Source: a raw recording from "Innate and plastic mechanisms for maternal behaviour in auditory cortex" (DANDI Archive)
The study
The authors imaged calcium in excitatory or inhibitory neurons of the auditory cortex of female mice while playing pure tones, recorded pup distress calls and time-morphed calls. They ask how much of the cortex's sensitivity to pup calls is innate and how experience with pups and oxytocin shape it.

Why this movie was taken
It is one of many recordings across mice and sounds, not chosen for what it shows, and may be uneventful. It shows the left auditory cortex in vivo of a C57BL/6 virgin female co-housed with a mother and litter. Two-photon imaging of a calcium indicator (not named) in excitatory neurons; a cell brightens as calcium rises with firing. Prototypical calls (most common interval between syllables; apparently j4b, j8a) and a non-prototypical call (apparently j3a) were played; sound times are not stored, so changes cannot be tied to a particular call. One grey panel, about 0.26 s per frame, 59.14 s, an excerpt of raw frames 415-648 of 1220; clip time starts at 0. Running mean of 3 frames (0.8 s) blurs fast events; slight spatial smoothing, fixed contrast, gamma 0.7, enlarged 1.5-fold. No motion or bleaching correction; scale unknown; view may be rotated or mirrored.

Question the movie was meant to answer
Do excitatory neurons in this field change in brightness while pup calls are played, and if so which cells, when and for how long?

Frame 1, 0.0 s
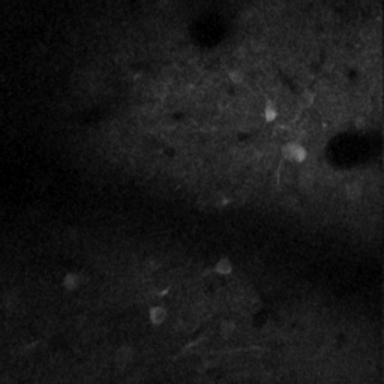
The movie looks into the auditory cortex of a living mouse, where excitatory neurons carry a calcium indicator. When such a neuron spikes, voltage-gated channels let calcium into its soma and dendrites, the indicator binds it and brightens, and pumps then clear the calcium; the signal fades over a second to several seconds, longer after prolonged firing. In other work, auditory cortical neurons answer sound sparsely (PMC2214813), and maternal experience strengthens left auditory cortex responses to pup calls (PMC13321355). The recording asks whether these cells' calcium changes while such calls play.

Only a handful of somata stand out now, so firing is probably sparse, though one frame cannot separate activity from indicator level. Two neurons below the broad dark band show a brighter rim around a dimmer centre, as expected when indicator stays in cytoplasm and out of the nucleus; a thin process leaves one of them. Above the band, a small soma and a close pair, probably two touching cells with a fine neurite, are brighter and more filled, from higher calcium, heavy expression or the plane of section. Diffuse neuropil glow comes from mingled dendrites and axons. The unlabelled round and oval gaps are probably blood vessels, and the band is probably the shadow of a surface vessel, so cells beneath it may go undetected.

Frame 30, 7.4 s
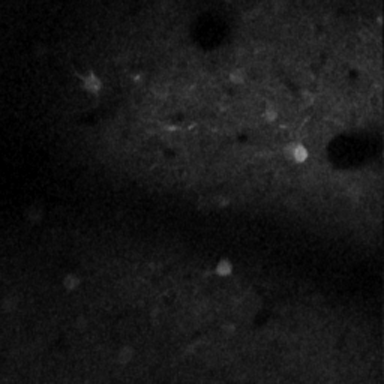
Several excitatory neurons fire almost together in the first two seconds, then others follow alone. The soma just below the band, now showing a forked neurite, rises about fourfold to a peak near 2.0 s. The cell farther left and the small soma above the band also brighten by about 1.5 s, the small soma having begun with raised calcium. All then fade over several seconds; the forked cell is still above its starting level at 7.4 s, so slow indicator unbinding or continued spiking probably prolongs its signal. The lower rimmed cell only fades. From about 6.4 s one member of the close pair brightens alone, supporting two separate cells, and a previously undetected neuron with short dendrites appears at upper left.

Neurites also light transiently: curved processes beside and below the pair near 1 s, a row of segments near 2 s and again from 7.2 s, a spot at the band's upper edge and a long process at upper left between 4 and 6 s. They may belong to neurons whose somata lie outside the plane. Vessels and faint resting cells keep their form throughout, which argues against focus drift. The early group and the later staggered firing could reflect call responses or spontaneous activity.

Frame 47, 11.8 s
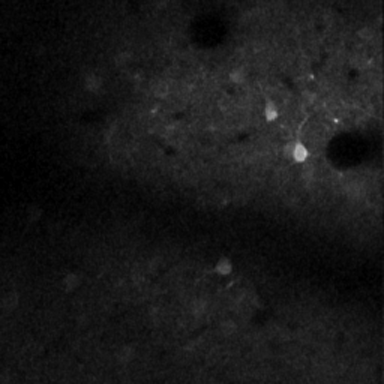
Two neighbouring excitatory neurons fire in quick succession after a quieter spell. Until about 10 s calcium mostly clears: the upper-left neuron loses its dendritic outline by 9.0 s, the row of neurite segments fades after about 8 s, and the active member of the close pair dims. Then, between 10.5 and 11.3 s, the small soma near the pair brightens abruptly along with a tapering process, probably a dendrite invaded by back-propagating spikes. By 11.8 s it is already fading as the pair's active cell flares from about 11.5 s and fills its own curved neurite, while its partner barely changes, so the calcium rise is cell-specific.

A rise completed within about 0.8 s, no longer than the frame averaging, followed by a slower fall fits a brief burst and then calcium clearance and indicator unbinding. One bright point near the large vessel starts at 11.0 s, slightly before the active cell, and another rises with it; they may be spines, boutons or neurites crossing the plane. Onsets a second or so apart could reflect shared input, perhaps a call, or chance. The soma below the band keeps fading, so the activity is local and sparse.

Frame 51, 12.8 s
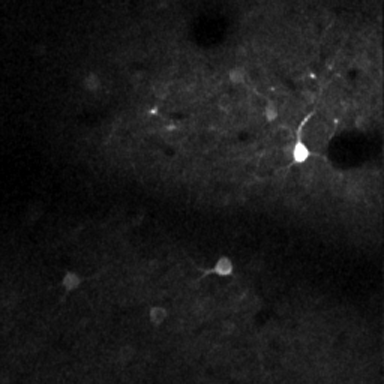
Excitatory neurons on both sides of the dark band now raise calcium within about a second of one another. The pair's active cell saturates the display by 12.3 s, probably because it fires a longer burst. Calcium signal fills its beaded main dendrite and reveals thin basal processes, consistent with back-propagating spikes, though the frames cannot show the direction of spread. Its rim and dimmer centre merge because the display saturates, so this is not evidence of calcium entering the nucleus.

Below the band, the fading soma reverses from about 12.0 s and lights its forked neurite, a cell farther left brightens from 12.3 s with fine processes, and a rimmed neuron emerges between 12.3 and 12.8 s. Above it, a bright point at upper left and one of the row segments flare at the same time. The small soma near the pair continues to dim, so the rise is selective. Shared input, perhaps a call, or a spontaneous network event could recruit these cells, and chance overlap is possible. Vessel gaps and faint resting cells keep their outlines, so the newly visible processes gained calcium and were not brought into focus.

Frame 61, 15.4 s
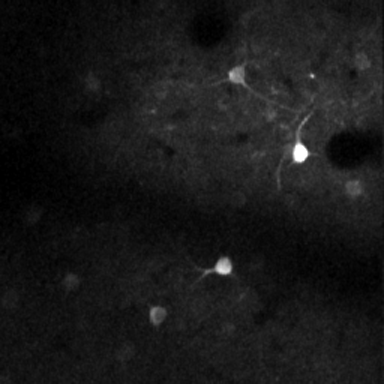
A second group of excitatory neurons fires about three seconds after the first. The rimmed neuron below the band gains calcium until about 14.1 s, briefly showing short dendrites, then fades. Its forked neighbour fires again: its soma rises from about 14.3 s by half as much again, to its highest level so far, and its process brightens with it. By 14.8-15.4 s a faint neuron near the upper vessel brightens abruptly along with several long dendrites, and a soma below the large vessel rises at the same moment. Three cells rising within about half a second fit shared input better than steady one-by-one recruitment, though successive calls, spontaneous activity or chance could each produce it. The cell farther left only declines.

The pair's active cell remains saturated, hiding any somatic decline, while its beaded dendrite dims and its basal processes fade. Thin dendrites clear calcium quickly because they have much membrane for their volume. A separate curved process beside it emerges from about 14.6 s as those branches fade, so it may belong to the partner or to a neuron outside the plane.

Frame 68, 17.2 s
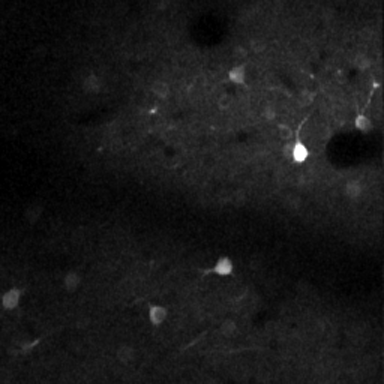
The sequence of firing continues in different excitatory neurons. The neuron beside the large vessel shows its distal dendrite and a bright point, perhaps a branch point, from about 15.9 s. Its soma is faint at 16.4 s and rises steeply to 17.2 s, roughly half a second to a second behind the dendrite. A distal-first rise could reflect dendritic input or a dendritic spike before somatic firing, or calcium rising faster in a thin process; the bright point could also belong to a crossing neurite.

Below the band, a soma at the far left rises abruptly between 15.6 and 16.6 s with a fine process, then begins a slow decay, fitting a burst. The rimmed neuron adds a smaller second rise near 17 s, and separate neurite segments follow.

The neuron near the upper vessel loses its long dendrites before its soma, as expected if thin branches clear calcium faster, and the curved process beside the pair fades. Faint rimmed somata and vessel gaps look the same as before these events, so this turnover reports changing activity and not a new focal plane. The pair's active cell stays saturated.

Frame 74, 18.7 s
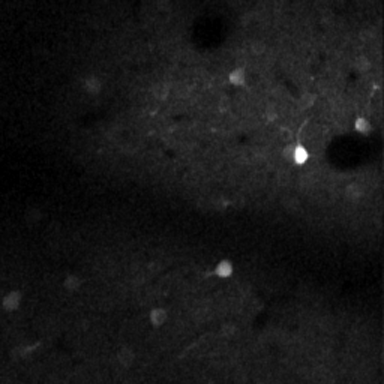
Most of the active excitatory neurons are now clearing calcium, with little new recruitment. Below the band, the rimmed neuron and the far-left soma fade gradually, and the nearby neurite segments dim. The forked neighbour loses signal mainly from its processes while its soma stays bright, as expected if thin neurites clear calcium faster. The pair's active cell shows the same pattern: its dendrite dims from the far end, while its soma is still saturated at its core, although the saturated area has shrunk by about a quarter, so somatic recovery has begun.

The neuron beside the large vessel is the exception. Its soma reaches a plateau at 17.4 s and holds it through 18.7 s, while its distal dendrite and bright point peak at 17.4 s and lose about half their signal. Somatic spiking probably continues, or its indicator is slower to release calcium than the thin branch. The tissue shifts slightly within the plane near 18.4 s, but resting cells and vessels keep their form, so the dendrite's loss is probably clearance.

A small spot at the band's upper edge emerges at 17.4 s, peaks near 17.9 s and partly fades, perhaps a brief calcium rise in a neurite from an unseen cell.

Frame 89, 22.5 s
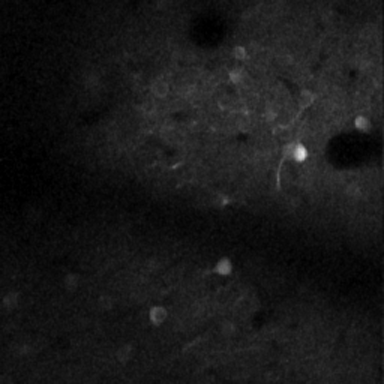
The excitatory neurons mostly clear calcium until about 21 s, then a new, selective round begins. The pair's active cell drops below display saturation between roughly 20 and 21 s, revealing a falling soma after its dendrite has already faded. This slow recovery probably reflects a long, strong burst plus slow indicator unbinding. The far-left soma also fades, and the nearby neurite segment fades after a second small rise near 19.7 s.

The neuron beside the large vessel fires again at 21.0-21.8 s, raising its soma by about half, this time with little signal in the distal process. The rimmed neuron below the band brightens between 21.2 and 22.0 s, while its forked neighbour continues to decline. Near 22.3 s a soma by the upper vessel and a curved process beneath the pair's dim partner rise together with short neurites. The process meets the partner's edge, but the partner's soma does not brighten and another process beyond the pair lights with it, so it may be a neurite crossing behind the cells as easily as a dendrite of the partner.

The spot at the band's edge flickers, with further rises near 20.7 s and from about 22.3 s.

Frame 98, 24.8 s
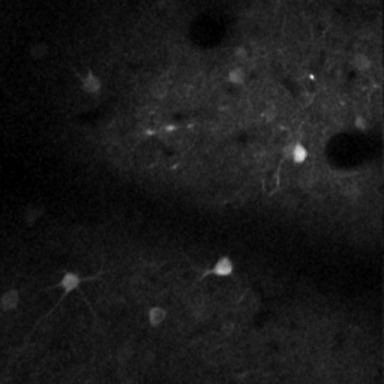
Excitatory neurons on both sides of the band enter a new round of firing, again in sequence. The forked neuron below the band reverses its decline first, climbing from about 23.0 s and refilling its process, so a fresh burst probably tops up calcium it had not finished clearing. The pair's active cell makes a small rise at the same time, peaking near 23.8 s without lighting its main dendrite, probably a few spikes. The cell farther left follows late: barely visible until 24.1 s, it brightens by 24.8 s with several long dendrites, as expected if back-propagating spikes open dendritic calcium channels.

The upper-left neuron begins to rise near 23 s, before the row of neurite segments flares at 24.3 s. It also led the row near 7 s, but one segment flared near 12 s without it, so they may share input at times and are unlikely to be one cell.

Meanwhile the neuron beside the large vessel dims, the band-edge spot disappears, and the process beneath the pair peaks near 23.3 s and fades while a second fine branch appears. Resting cells and vessels remain in view, so this turnover is mostly activity.

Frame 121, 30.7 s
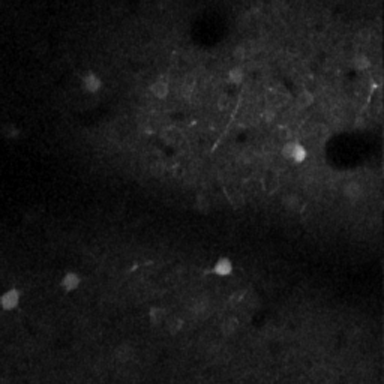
Some excitatory neurons clear calcium from the last round, while others fire again in smaller bursts. The far-left soma below the band brightens by 26 s with a fine process, dips, rises again near 28.4 s and once more from 30.5 s, so repeated spiking and not slow unbinding alone sustains it. The forked neuron adds a fresh rise at 27 s and then dims slowly, and the pair's active cell makes a small one just after. The cell farther left loses its long dendrites between 25.9 and 26.9 s but keeps a visible soma, again consistent with faster clearance from thin processes.

The row of neurite segments peaks near 25 s and fades, while the upper-left soma dips and brightens again near 29 s, so their shared return is not strong evidence that they belong to one cell.

Later signals are brief or thin: a rimmed neuron above the band rises sharply at 29-29.7 s and is weaker by 30.7 s, a branched neurite above the large vessel lights from 28.9 s, and a long beaded dendrite emerges below the upper vessel at 30.7 s. Abrupt onsets against unchanged resting cells and vessels fit brief firing.

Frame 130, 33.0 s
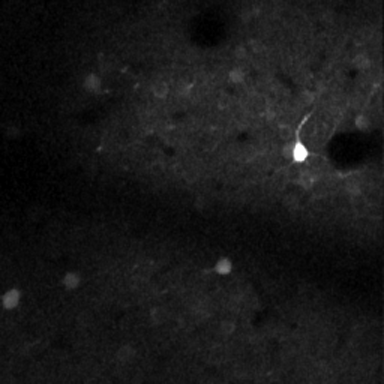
The pair's active neuron fires another strong burst, about 20 s after its first, while most other cells keep clearing calcium. Its soma climbs from about 31.5 s and saturates the display by 32.3 s. The main dendrite follows the same course, faint at 31.7 s and bright by 32.3 s, then thin basal processes emerge by 33.0 s. Back-propagating spikes opening dendritic calcium channels would explain this. The partner does not brighten. The far-left soma reaches its highest level so far just before, at 31.2 s, then declines, while the forked neuron and the cell farther left dim throughout, so this burst lacks the wider recruitment seen at 12.8 s. A call could drive it, but so could spontaneous input.

The branched neurite of 30.7 s probably belongs to the neuron beside the large vessel, because that soma appears at its lower end by 31.2 s. The dendrite began about two seconds earlier and fades while the soma stays modestly raised. So long a lead is too slow for a single spike's spread; local dendritic input before somatic firing is possible, as is a separate crossing neurite. A mesh of neurites near the upper-left soma lights around 32.3 s and mostly fades by 33.0 s, perhaps a brief dendritic event.

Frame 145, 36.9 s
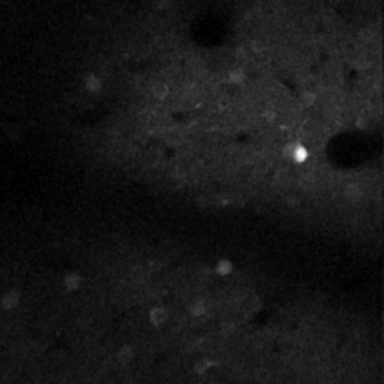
The pair's active neuron recovers from its second burst in the usual order. Its thin basal processes fade by about 33.8 s, the main dendrite strengthens to about 33.3 s and then dims to a trace by 36.9 s, and the soma's saturated core shrinks steadily from about 34 s until it is gone. The soma was saturated for about four and a half seconds, against more than eight in the first burst, so this one was probably shorter or weaker.

A curved process below the pair emerges at 33.8 s, is clearest near 34.3 s and is almost gone by 36.4 s. It brightens while the active cell's main dendrite is falling, and it flared strongly near 23 s when that dendrite was silent. It therefore probably belongs to the partner or to a neurite passing behind the pair, and not to the active cell; the partner's own soma stays dim.

The far-left soma loses much of its signal, and the forked neuron dims more slowly. Below the band, the rimmed neuron and a neighbour strengthen modestly by 35.6 s, the upper-left soma makes a small rise near the same time, and a cell with a short process appears by 36.9 s, probably from weak firing. The tissue jolts slightly within the plane near 34.8 s, without a change in which resting structures are visible.

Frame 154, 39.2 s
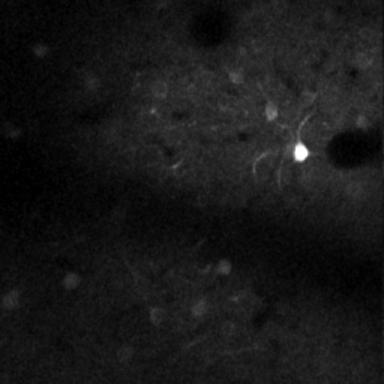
The pair's active neuron fires a third strong burst, only about seven seconds after the second began. Its soma, never fully recovered, starts upward after 37.1 s and saturates more widely from about 38.4 s. The main dendrite strengthens only modestly, reaching about a third of its earlier burst level by 38.9 s and holding there at 39.2 s, so dendritic calcium loading is still limited, perhaps because the spikes are few or spread out. Two curved processes appear to the side and below. Both were bright near 1 s while this cell and its main dendrite were quiet, so they more likely belong to other neurons that fire at about the same time.

Other excitatory neurons join in sequence. The soma beside the large vessel rises by 37.6 s and stays slightly raised. The small soma near the pair builds slowly, then brightens with a thin process by 39.2 s. From 38.9 s fine neurites light on both sides of the band while most somata below it barely change. Shared input, perhaps a call, is possible, but spontaneous activity or chance overlap could also explain this.

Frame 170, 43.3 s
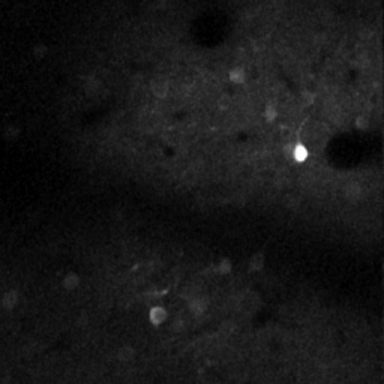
The pair's active cell now loads its dendrites fully, and firing then passes to cells on both sides of the band. Its main dendrite jumps from about 39.9 s to its strongest signal so far at 40.7 s with basal processes lit, probably from a second, denser part of the burst. It then clears while the soma stays saturated, and the basal processes vanish by 42.0 s, consistent with faster clearance from thin branches. The small soma near the pair peaks at 39.7 s, and the soma near the upper vessel brightens at 40.2-41.0 s and declines slowly.

A rimmed excitatory neuron below the band follows. Its soma is barely visible through 40.5 s, a faint ring at 41.2 s and bright by 42.2 s, then starts to fade by 43.3 s. The dim nucleus stays visible as its rim brightens, which fits a burst. A neurite just above it lights first, from 40.2 s. If it belongs to this cell, dendritic input or faster calcium rise in a thin process could explain the lead, but it may come from another neuron. A soma beside the forked neuron rises weakly near 42.5 s. This staggered firing could follow calls or be spontaneous.

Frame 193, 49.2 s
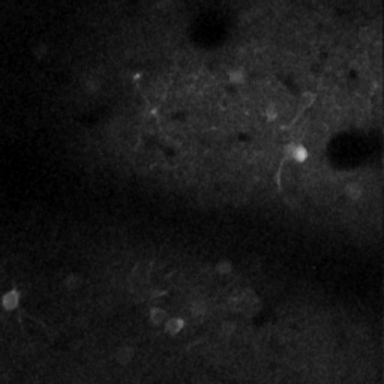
After several seconds of calcium clearance, a new round of firing begins in different excitatory neurons. The rimmed neuron fades mostly by 45.3 s, and the pair's active cell falls below saturation near 46 s and declines, apart from a small rise at 48 s. The neurite above the rimmed neuron flares near 46.1 s with fine radiating branches while that soma stays dim, so it more likely belongs to another cell than I allowed at 43.3 s, or signals a local dendritic event.

Between 48.1 and 49.2 s the far-left soma brightens sharply with several thin processes, and a cell touching the rimmed neuron emerges. Abrupt somatic rises fit bursts with back-propagating spikes. The curved process beneath the pair strengthens from 48.1 s together with a process beyond the pair, while the partner's soma has not clearly changed and the active cell's main dendrite is nearly silent. The process could be a dendrite of the partner or a neurite passing behind both cells. Neurite points at upper left peak at different times. A shared input such as a call could recruit these cells, though spontaneous firing or chance may explain it.

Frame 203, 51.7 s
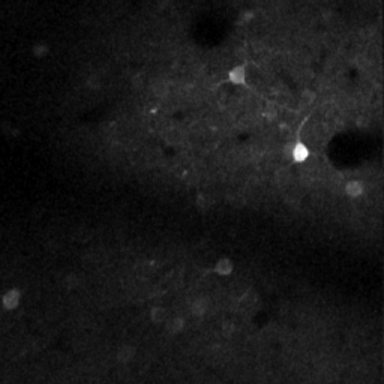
Firing passes to the pair's partner, then to its active cell and other excitatory neurons. The partner makes its clearest rise of the movie so far, modest and peaking near 49.9 s, while the curved process beneath it is still bright; the process is nearly gone by 51.2 s as the partner eases back. This supports a link between them, though the process began to brighten more than a second before the soma. From about 50.9 s the active cell climbs steeply and saturates by about 52 s. Its main dendrite brightens alongside, fitting a fourth strong burst with back-propagating spikes.

Between 51.2 and 51.7 s the neuron near the upper vessel brightens abruptly and fills several dendrites. Its soma was already in view, so a burst explains this. The forked neuron just below the band begins a gentler rise with its process, while the soma below the large vessel has been strengthening since about 49.4 s.

The far-left soma loses its processes first and stays raised, and the cell touching the rimmed neuron fades. A bright point above the pair flares at 50-50.7 s. Shared input, perhaps a call, could recruit the late responders, as could spontaneous activity.

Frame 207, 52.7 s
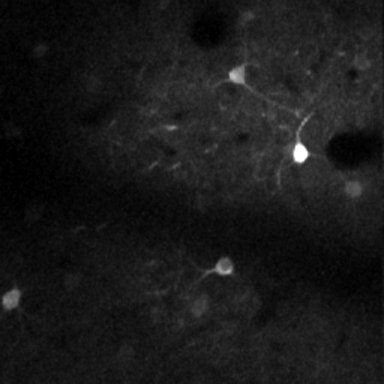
Several excitatory neurons on both sides of the band are now loading calcium together, and their dendrites fill as well as their somata. The forked neuron, the rimmed soma just below the band, brightens steadily with its branching process. Its rim gains more signal than its centre, as expected when most indicator lies in the cytoplasm. The far-left soma also rises again with a fine process. The neuron near the upper vessel pauses near 52.5 s after its first rise, while its long dendrite toward the pair becomes more continuous.

The pair's active cell stays saturated. From 52.0 s a basal process grows clearer from its own base, while the partner stays dim, so this process probably belongs to the active cell. It runs into the place where the curved process ended, and two neurites probably overlap there.

Short neurite segments flare on both sides of the band by 52.5-52.7 s. Faint resting somata lose contrast only because the neuropil around them brightens, and vessel gaps hold their depth, so the plane has not moved. The combined rise is the broadest so far and better supports shared or coincident firing, whether call-driven or spontaneous.

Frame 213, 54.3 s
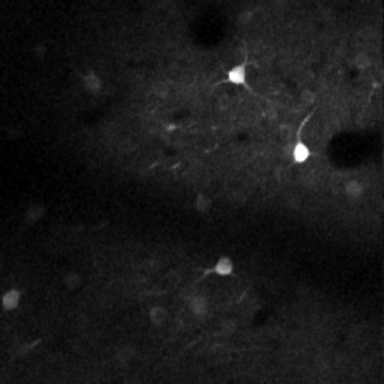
The neuron near the upper vessel fires a second, stronger burst, then its dendrites recover before its soma. Its soma doubles from about 52.7 s to near saturation by 53.5-54.0 s. The long dendrite toward the pair fills most clearly, with a fork, around 53.3 s, then its far part fades by 54.3 s while the short proximal dendrites remain. Distal-first loss fits faster calcium clearance from thin branches.

The pair's active cell stays saturated and its main dendrite peaks near 53.3 s and stays lit, but its basal process fades from about 53.5 s. Other cells fire meanwhile: a soma at the band's upper edge rises at 53.0-53.5 s, a segment of the neurite row reaches its highest level at 53.2 s, and the upper-left neuron brightens from 54.0 s. The forked neuron's dim centre fills later than its rim and stays bright as the rim falls. It did the same near 13-15 s. Vessels and resting cells are unchanged, so a new plane is unlikely; a delayed signal from some indicator in the nucleus, which calcium can enter freely in hippocampal neurons (PMC1950097), or from cytoplasm above and below it, is possible.

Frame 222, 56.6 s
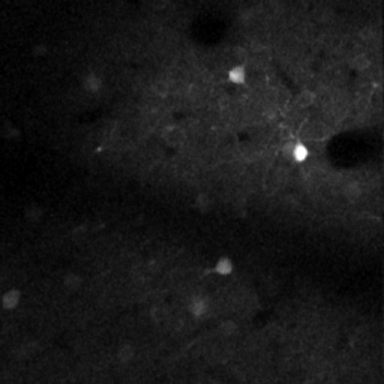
Most of the recently active excitatory neurons are now clearing calcium. The neuron near the upper vessel loses its remaining proximal dendrites by about 55.8-56.6 s, while its soma declines gradually and stays well above the neuropil, extending the branch-before-soma recovery. Below the band, the forked neuron's process fades more than its soma, and the far-left soma dims. One neuron between the forked and rimmed cells does the opposite: its soma doubles between 54.8 and 55.6 s before fading, probably a separate burst.

The pair's active cell remains saturated over a shrinking core as its main dendrite dims steadily. Yet beaded fine branches strengthen near that dendrite's base, especially from 55.8 to 56.3 s, and one reaching toward the large vessel is clear by 56.6 s. They could be the cell's oblique dendrites, the partner's branches, or neurites from another neuron. A new burst in the active cell should also have refilled its main dendrite, so neurites of another cell, or a local dendritic event, are more likely. Resting somata and vessel gaps look the same as earlier, which makes a shifted plane an unlikely cause.

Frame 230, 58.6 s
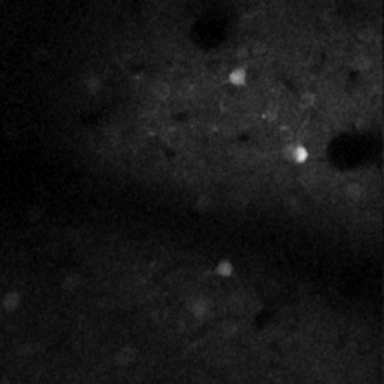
The excitatory neurons keep clearing calcium, with no convincing new somatic burst. The fine branches around the pair's active cell, including the one toward the large vessel, fade together between 56.8 and 57.6 s, along with what remained of its main dendrite. Its soma then loses its fully saturated core, about six seconds after the fourth burst began. The neuron near the upper vessel, the forked neuron and the far-left soma dim more gradually, and the forked neuron's process nearly disappears.

Rapid clearance from thin processes best explains the branch loss, because the slight sideways shift of the tissue comes later, near 58.4 s, and resting somata and vessels remain in view. A neurite point at upper left makes a small rise near 57.9 s, and a bright point above the pair starts at 58.4 s but is too brief to interpret.

Over the clip, a few excitatory neurons show calcium rises lasting seconds, most clearly the active cell's four strong bursts. Without sound times, these cannot be separated into call responses and spontaneous firing.

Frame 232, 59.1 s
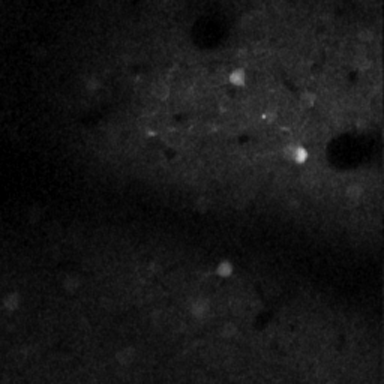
The excitatory somata are still clearing calcium as the clip ends, while two small neurite sites gain signal. The pair's active cell dims slightly further, as does the neuron near the upper vessel, and the forked neuron changes little, so no soma shows a new burst.

The compact point above the pair brightens through 59.1 s, as does one segment at the far end of the row of neurite segments, while the other segments in that row barely change. The point is therefore more sustained than I allowed at 58.6 s, although averaging over three frames leaves its true onset uncertain. It also flared near 1.3 and 50.7 s, so it is a repeatedly active site: a spine, a bouton or a neurite crossing the plane. Local synaptic input or spiking in cells outside the plane could load both sites with calcium. The clip ends before either site recovers.

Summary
Excitatory neurons of the auditory cortex admit calcium when they spike; the indicator brightens, then fades over seconds as calcium clears and the indicator unbinds. Activity here is sparse and selective. One cell of a touching pair fires four strong bursts, starting near 11.5, 31.5, 38 and 50.9 s, while its partner mostly stays dim, with one modest rise near 49.9 s. Its main dendrite brightens with the soma, except in the third burst, when strong dendritic loading waits until about 40 s. This probably reflects back-propagating spikes, and the dendrite fades before the soma, as expected in thin processes with much membrane for their volume.

Other neurons join in changing combinations: the forked neuron at about 0.3, 12, 14, 23, 27 and 52 s, the neuron near the upper vessel at 14.8, 40.2 and 51.2 s, the far-left soma near 16, 25, 31, 49 and 52 s, and the rimmed neuron near 13 and 42 s. Somatic onsets do not coincide clearly more often than expected by chance. After about 56 s somata mostly decline. Resting cell outlines and vessel gaps stay constant apart from sideways shifts of at most two pixels, so the appearing and vanishing branches mainly report calcium and not focal drift.

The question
The movie answers the question partly. Excitatory neurons clearly change brightness, most convincingly the pair's active cell: modest at 0.0 s, saturated with a lit dendrite at 17.2 and 33.0 s, bright again at 51.7 s and declining at 59.1 s. Its first burst keeps the soma saturated for about eight seconds and its second for about four and a half. The neuron near the upper vessel is faint at 0.0 and 33.0 s but bright at 17.2 and 51.7 s. The forked and far-left neurons also rise for several seconds. Whether pup calls drive any of this cannot be judged, because sound times are missing. The same field recorded with pure tones shows similarly strong bursts in the same active cell and upper-vessel neuron, so such bursts are not specific to pup calls, and auditory cortex also fires without sound (PMC6968873). Saturation and frame averaging limit exact onsets, durations and amplitudes.

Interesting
1. *Recurrent pairing.* The neuron near the upper vessel rises within about three and a half seconds of the active cell's burst onset in three of four episodes, but not the second. With tones it also joins the active cell's two strong bursts, but fires three times apart from them. They could share input or be connected, or this may be chance. Confidence is low. Cross-correlation over all 1220 frames, with shuffled controls, would test it.

2. *Distal-first signal.* A dendrite seeming to belong to the neuron beside the large vessel rises before its soma near 16 s, by under a second, and near 29 s, by about two seconds; it also flares near 3, 48 and 54 s without the soma. This could be local dendritic activity or a crossing neurite from another cell. Confidence is low. Fast volumetric imaging with a calcium-independent structural marker would separate these.

3. *Unequal neighbours.* One cell bursts repeatedly while its touching partner changes little. A curved process beneath the pair flares most strongly near 1 and 23 s, following neither soma closely, so its owner is unsettled. The contrast could reflect different inputs, excitability or indicator level. I am confident of the contrast, not its cause. Targeted patch recording from both cells, with calls timed, would distinguish these.

